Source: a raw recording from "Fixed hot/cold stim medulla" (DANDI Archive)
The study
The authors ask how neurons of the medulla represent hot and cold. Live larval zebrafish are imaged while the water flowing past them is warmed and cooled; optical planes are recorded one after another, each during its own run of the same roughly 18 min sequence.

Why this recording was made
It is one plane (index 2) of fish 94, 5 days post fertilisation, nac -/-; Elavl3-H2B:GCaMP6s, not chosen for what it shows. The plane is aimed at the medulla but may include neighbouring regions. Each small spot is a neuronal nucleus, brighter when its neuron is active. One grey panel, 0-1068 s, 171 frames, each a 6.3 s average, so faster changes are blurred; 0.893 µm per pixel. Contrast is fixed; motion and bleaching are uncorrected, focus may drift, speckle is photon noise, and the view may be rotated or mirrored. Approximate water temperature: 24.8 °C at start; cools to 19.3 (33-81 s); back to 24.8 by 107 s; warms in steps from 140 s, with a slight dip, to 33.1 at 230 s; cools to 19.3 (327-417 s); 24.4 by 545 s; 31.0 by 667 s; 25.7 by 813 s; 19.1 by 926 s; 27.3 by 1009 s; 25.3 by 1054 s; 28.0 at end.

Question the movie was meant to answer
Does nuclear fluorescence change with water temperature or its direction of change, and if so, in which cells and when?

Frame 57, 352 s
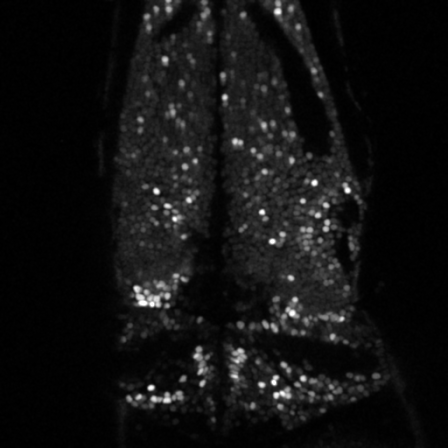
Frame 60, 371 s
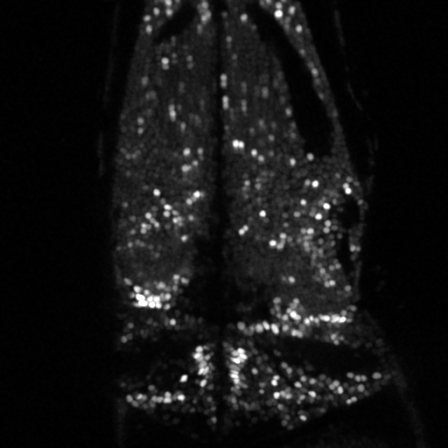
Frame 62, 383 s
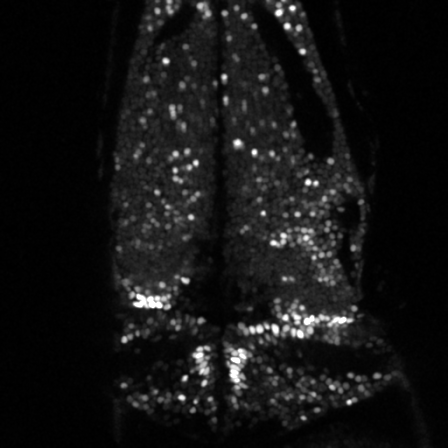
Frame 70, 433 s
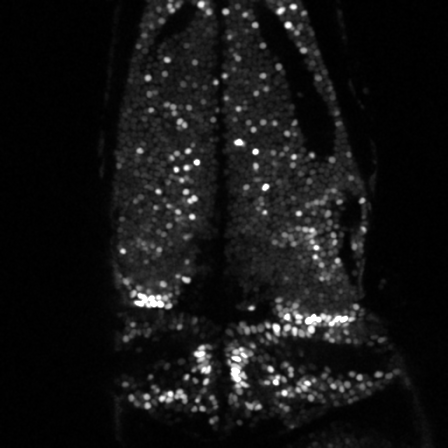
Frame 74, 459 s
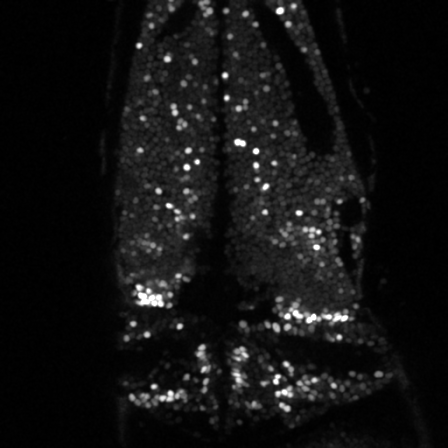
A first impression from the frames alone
The boundary row answers cooling from heat but barely answers equal or faster cooling from neutral water. Seen: the row is bright at 364-459 s (ramp from about 31 °C) and at 804-823 s (about 31 to 25.7 °C), but almost dark at 82 s and 911 s, with only a few outer cells by 942 s. From the background temperatures, the falls at 33-81, 741-813 and 877-926 s are all about 5 °C, and the one that drives the row is the slowest. Neither cold, size of fall nor rate of fall predicts this. Inference: the row signals departure from recent heat, gated by thermal history or by starting temperature, such as a relief-from-heat signal. A temperature-driven shift of the plane is the main rival.

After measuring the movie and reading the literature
Some fish neurons notice cooling mainly after heat
In one young zebrafish, a row of about 17 nerve cells where the hindbrain meets the cerebellum lit up more when hot water cooled than when lukewarm water cooled about as far and faster, but the next optical plane repeated this only in part and the two other fish could not test it.

What the claim needs and could not get comes first: matched cooling ramps from hot and neutral water in random order, tail recording, and the same row in other fish. None exists here. A specificity test that could be run went against the row: clumps of equal size elsewhere match its heat preference about one time in ten.

What is seen is this. A larval zebrafish was cooled four times, twice from heat and twice from neutral. In this plane the outer file of nuclei at the hindbrain-cerebellum edge rose by a median of 8.1 dF/F in the slow 31 to 26 °C fall, but only 0.53 and 0.30 in similar, faster falls from 24-25 °C; 10/10 nuclei favoured heat over the first neutral fall and 9/10 over the second. The response starts near 28 °C, so cold is not its trigger. The second contrast is softer than the first reader thought: taken as peaks, the last neutral fall reached 2.66 against 11.0, or 5.5 against 7.7 in seven strictly detected cells.

Focus shift alone is unlikely. The same nuclei are found with the bright epochs omitted and neighbours barely change, though some shift in the long cooling cannot be excluded. Midline cerebellar cells answered the neutral falls, so those stimuli reached the brain.

The next plane, a separate run of the same fish, repeats part. Its outer file favours heat over the first neutral fall in 13/18 nuclei, but over the last in only 11/18. Its inner file reverses in 18/21. The most repeatable cells are those of the other-side edge cluster: 13/13 and 11/13 favour heat over the first neutral fall, and 10/13 and 9/13 over the last, although in plane 2 they had not recovered before that fall and reached the same level in it. Heat preference is no rule of these brains: in fish 62, 89 of 195 cooling responders prefer neutral falls and 10 prefer heat; fish 88 is split 58 to 53.

The best reading, about 40%, is that some edge cells need recent heat or a warm start before cooling drives them. A rate-times-recent-heat model gives R2 0.80 in the outer row; a thresholded fall below the recent mean, without heat gating, gives 0.74 and does better in the inner rows. Order effects and state changes remain. 'Relief' is untested.

No source paper was found (ten searches). The nearest opened paper, PMC10310322, reports slow cooling-tuned forebrain cells and nonlinear rhombomere 1-2 cells, without this comparison in the passages read. Three likely precedents could not be opened.

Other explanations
1. Trial-to-trial, state or motor-linked variability (about 30%). For: inner file flips preference between runs; outer c3 response is much smaller in plane 3; an isolated 230-262 s transient there (outer peak 5.1). Against: the other-side cluster leans the same way in both runs. No tail record; frame-to-frame correlation minima (0.91-0.95, lowest in c3 of plane 2) neither show nor exclude struggling.
2. Order: sensitisation by the long c2 episode and decay, or depression of c4 by c3 60 s earlier (about 20%). Fixed order, so not excluded; depression of c4 by c3 cannot explain weak c1, which comes first in the run.
3. Focal shift with temperature (about 5%). Against: same nuclei found with c2 and c3 omitted; dim neighbouring tissue changes medians by 0.06-0.53; no constantly bright row at rest in plane 2 or 3. Row-pattern correlation c1 to c3 0.66, but c2 to c1 only 0.42 and c2 to c4 0.38, so some shift in c2 is not excluded. The adjacent-plane z test was uninformative.
4. Pure cold, size or rate code (about 5%): cold R2 0.30, rate 0.59 in the outer file; c3 is the slower fall. Approximate temperatures and tissue lag leave some room.

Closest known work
Nearest opened: PMC10310322 (MINE, eLife 2023; passages). Same: larval zebrafish temperature neurons, including forebrain clusters most responsive to heating and to cooling over slow timescales, a heating-rate cluster almost confined to hindbrain, and strongly nonlinear neurons medially in rhombomeres 1 and 2. Differs, and what is left as new: matched coolings from hot and neutral, and edge cells at the hindbrain-cerebellum border that separate them; not in the passages read.
PMC10624821 (Drosophila, passages): ON cells track rate whatever the absolute temperature; the opposite property.
PMC11105118 (review, passages): says local processing in thermosensory relay structures is unclear; cites Palieri 2024.
PMC12151342 (opened; only reference passages returned): no match seen.
Not available to open, so unchecked leads: PMC10849091 (Palieri 2024), PMC5985529 (Haesemeyer 2018), PMC7299501 (Lin 2020, cerebellum).

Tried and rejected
Pure cold and pure rate models. Detection bias toward bright epochs (repeated with c2 and c3 omitted; same means). Treating the row as one population (files differ). Adjacent-plane correlation as a z meter: uninformative (0.14-0.26, raised by activity itself). A test of whether the outer row is special against equal-sized clumps elsewhere: not significant. Could processing have produced it? The 6.3 s averages blur onset but not minutes-long responses; gamma was undone; clipping affects c2 (140-207 row pixels at 255), with none at frames 14, 130 and 146 (82, about 811 and 911 s); a low F0 (about 10-11 of 255) inflates dF/F values but not the c3/c1 order within a nucleus; every plane has its own contrast, so plane-to-plane sizes should not be compared.

